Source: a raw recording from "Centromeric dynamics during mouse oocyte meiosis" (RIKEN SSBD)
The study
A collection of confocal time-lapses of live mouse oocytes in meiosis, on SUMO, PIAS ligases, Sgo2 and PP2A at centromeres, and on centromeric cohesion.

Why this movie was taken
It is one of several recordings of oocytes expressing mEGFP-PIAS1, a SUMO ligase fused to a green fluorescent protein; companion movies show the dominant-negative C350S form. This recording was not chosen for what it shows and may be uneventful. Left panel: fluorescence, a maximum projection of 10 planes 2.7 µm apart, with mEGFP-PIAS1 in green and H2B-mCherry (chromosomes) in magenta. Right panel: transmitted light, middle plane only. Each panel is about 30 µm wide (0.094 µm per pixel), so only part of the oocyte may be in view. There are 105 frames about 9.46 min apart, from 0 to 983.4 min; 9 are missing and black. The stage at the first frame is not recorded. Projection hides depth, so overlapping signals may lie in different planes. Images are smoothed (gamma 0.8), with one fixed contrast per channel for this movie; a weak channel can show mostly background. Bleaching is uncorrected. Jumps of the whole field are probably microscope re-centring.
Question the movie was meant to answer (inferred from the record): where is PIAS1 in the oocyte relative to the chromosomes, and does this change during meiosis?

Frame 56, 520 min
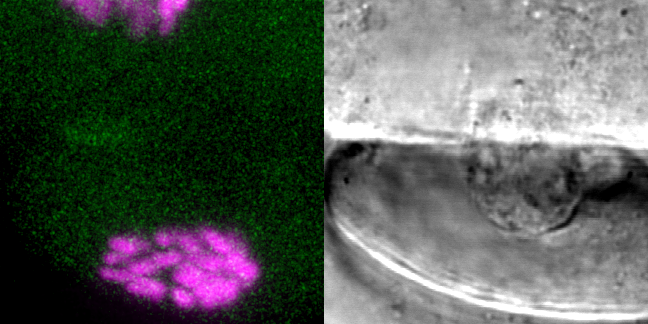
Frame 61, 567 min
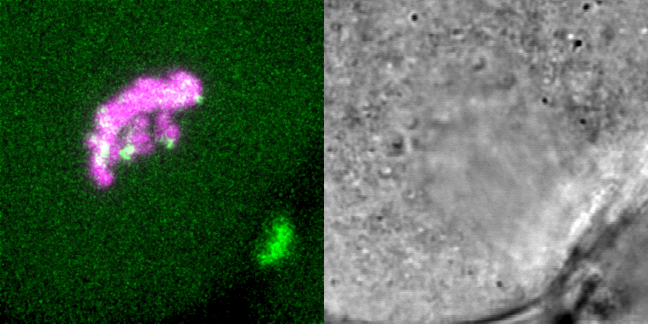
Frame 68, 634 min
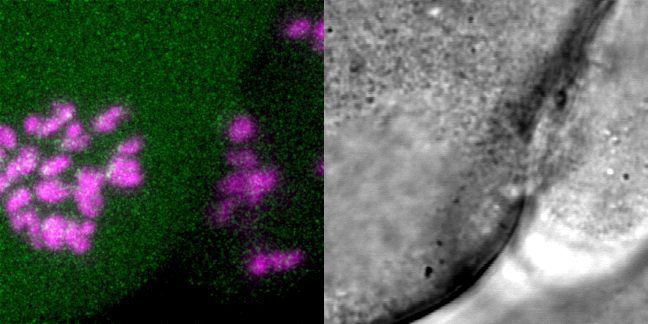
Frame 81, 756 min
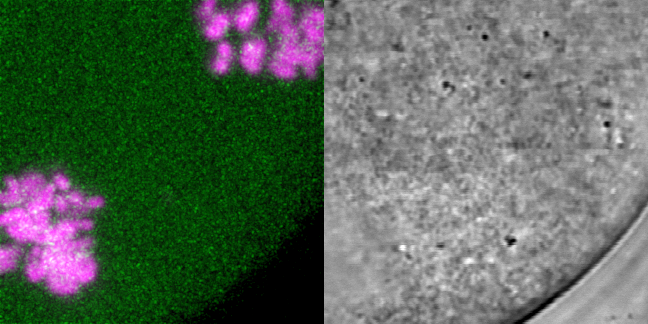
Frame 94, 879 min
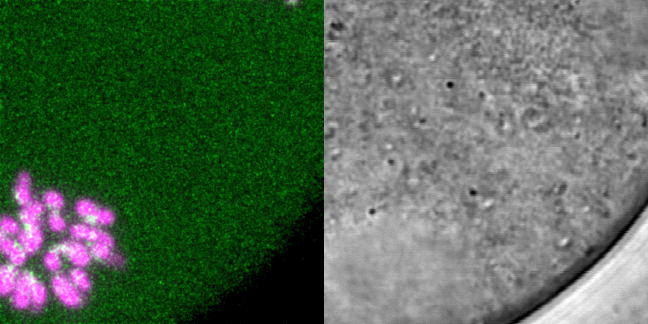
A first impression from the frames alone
Chromosomal PIAS1 foci come in two waves separated by about four hours. Seen: grains in the coating become distinct foci at 567-596 min, fade by 634 min to small grains, and are absent as distinct foci through about 652-785 min while an even coating stays. Foci return by 842 min and sharpen to 879 min. Earlier notes found nearly constant diffuse PIAS1 through these changes, so supply or bleaching does not easily explain them. Inference: binding switches between a chromosome-wide mode and a focal mode. The first wave falls at the meiosis I-to-II transition, when CDK1 activity is known to dip and recover. The second has no obvious cell-cycle trigger in view; ageing in meiosis II or slow SUMO build-up are candidates.

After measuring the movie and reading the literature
PIAS1 spots fade, then return in one egg
In one mouse egg, tagged PIAS1 gathers in bright spots on the chromosomes after the first division, fades, then slowly builds up again over about two hours; but that egg had apparently taken its polar body back beforehand, and the only other normal-PIAS1 egg seen to divide shows just a weaker second rise.

A clear fade and return of PIAS1 foci is seen in 1 of 4 wild-type oocytes, or 1 of the 2 that divide. Its cause is untested: there is no CDK1 reporter, centromere marker or inhibitor in these movies.

In this oocyte, mEGFP-PIAS1 coats the chromosomes from late metaphase I. After anaphase I the coat breaks into bright foci at chromosome ends or between sisters. The focal share of chromosome area climbs from 0.1% (539 min) to 9.9% (577 min) and falls below 2% by 634 min. From 652 to 804 min weak grain remains (0.7-2.1%). It then climbs: 2.3% at 813 min, 3.6% at 842, 7.0-7.6% at 889-908, without a later fall in view. The change is in brightness; the number of local maxima overlaps between trough and return. The coat also rises slightly, so this is added binding, not a switch.

Could the projection have produced it? It may exaggerate it, because the plate turns en face as foci return. It probably did not create it: folding en-face frames two or three times keeps the focal share at 4-9%, and frames matched for area and shape still differ. Real depth data are missing. Cytoplasmic GFP is flat by then, so supply does not explain it.

An important event was missed. At about 671-681 min the polar body boundary disappears, GFP around its chromosomes jumps from a quarter of the oocyte's level to nearly equal, and those chromosomes gain a coat. I infer re-fusion. The return therefore occurs in an abnormal cell, 110-160 min later.

Other oocytes give limited support. L11, the other divider, has foci from an hour before anaphase, a decline that never reaches zero, and a modest late rise while its chromosome area shrinks. L1, with no anaphase seen, gains foci once and keeps them; L14 has only weak late grain, coinciding with a turn. So anaphase is not required for foci. Two of two C350S oocytes, one of them dividing, show neither coat nor foci at sampled frames.

The first rise is expected: the nearest paper I opened, PMC12436617, credits Ding et al. 2018, the probable source, with a SUMO and PIAS requirement after anaphase I. I could not open Ding et al. What may be new is only the later return, and SUMO2/3 at metaphase II centromeres is already known. Best reading: slow re-accumulation in prolonged culture, about even odds, with re-fusion a serious rival. Normal oocytes followed for hours in metaphase II, in full 3D with a centromere marker, would decide.

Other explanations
1. Crowding/orientation in the projection as the whole cause: about 10%; as a contributor: likely, since the return coincides with an en-face turn. Against: folding test, matched frames, the resolved second set at frames 81-82 with R about 1.4. The folding test is only a crude stand-in for a real edge-on view; full 3D data would be needed.
2. Response to polar body re-fusion: about 30%. For: order of events; the second set gains its coat once it shares cytoplasm. Against: weak rise in L11 with no re-fusion apparent in view.
3. Partial CDK1 decline, ageing or spontaneous activation as the underlying trigger: about 25%, overlaps with the best explanation; untestable here. Chromosomes stay condensed to 983 min.
4. Overexpressed tagged ligase gathering at sites: about 15%; no endogenous PIAS1 comparison.
5. Supply, expression, bleaching: under 5% for the return (cytoplasm flat, ratios used).
6. Noise, clipping, display: under 3%. Clipping is 1% or less at the return; R is about 1 in metaphase I and in C350S. One fixed contrast per movie, so absolute levels are not compared between movies.

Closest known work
PMC12436617, opened at search terms: nearest paper opened; reports via citation that SUMO/PIAS act after anaphase I and that targets are unknown. Same: first rise. Left as new: only the fade and later return of PIAS1 on meiosis II chromosomes, in 1 oocyte clearly and 1 weakly.
Ding et al. 2018, not in PMC, NOT opened: probable source; may already show the rest.
PMC8206635, opened at search terms: review stating SUMO2/3 is at the centromeric region in mouse metaphase I and II; SUMO not PIAS1, no time course.
PMC9194678, opened at search terms: SUMO2/3 stained with PML around metaphase II chromosomes after 17 h culture; static.
PMC8967304, opened at search terms: 12 h ageing raises Aurora B signal and lowers PP2A in metaphase II; different proteins.
PMC11496499, opened at search terms: Aurora B colocalises with SUMO-2/3 in pre-MI, MI and MII; fixed, no PIAS1 passage found.

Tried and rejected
Crowding as whole cause: rejected by folding and matched frames, with the limits stated. Supply: rejected for the return. Coat-to-focus switch: not supported, coat rises with foci. Anaphase as a requirement for foci: contradicted by L1 and by pre-anaphase foci in L11. Normal polar body: apparently re-fuses. Focus count as a discriminator: failed, trough and return overlap. C350S control: no foci in 2 of 2. Searches for a second PIAS1 rise in meiosis II: no match.

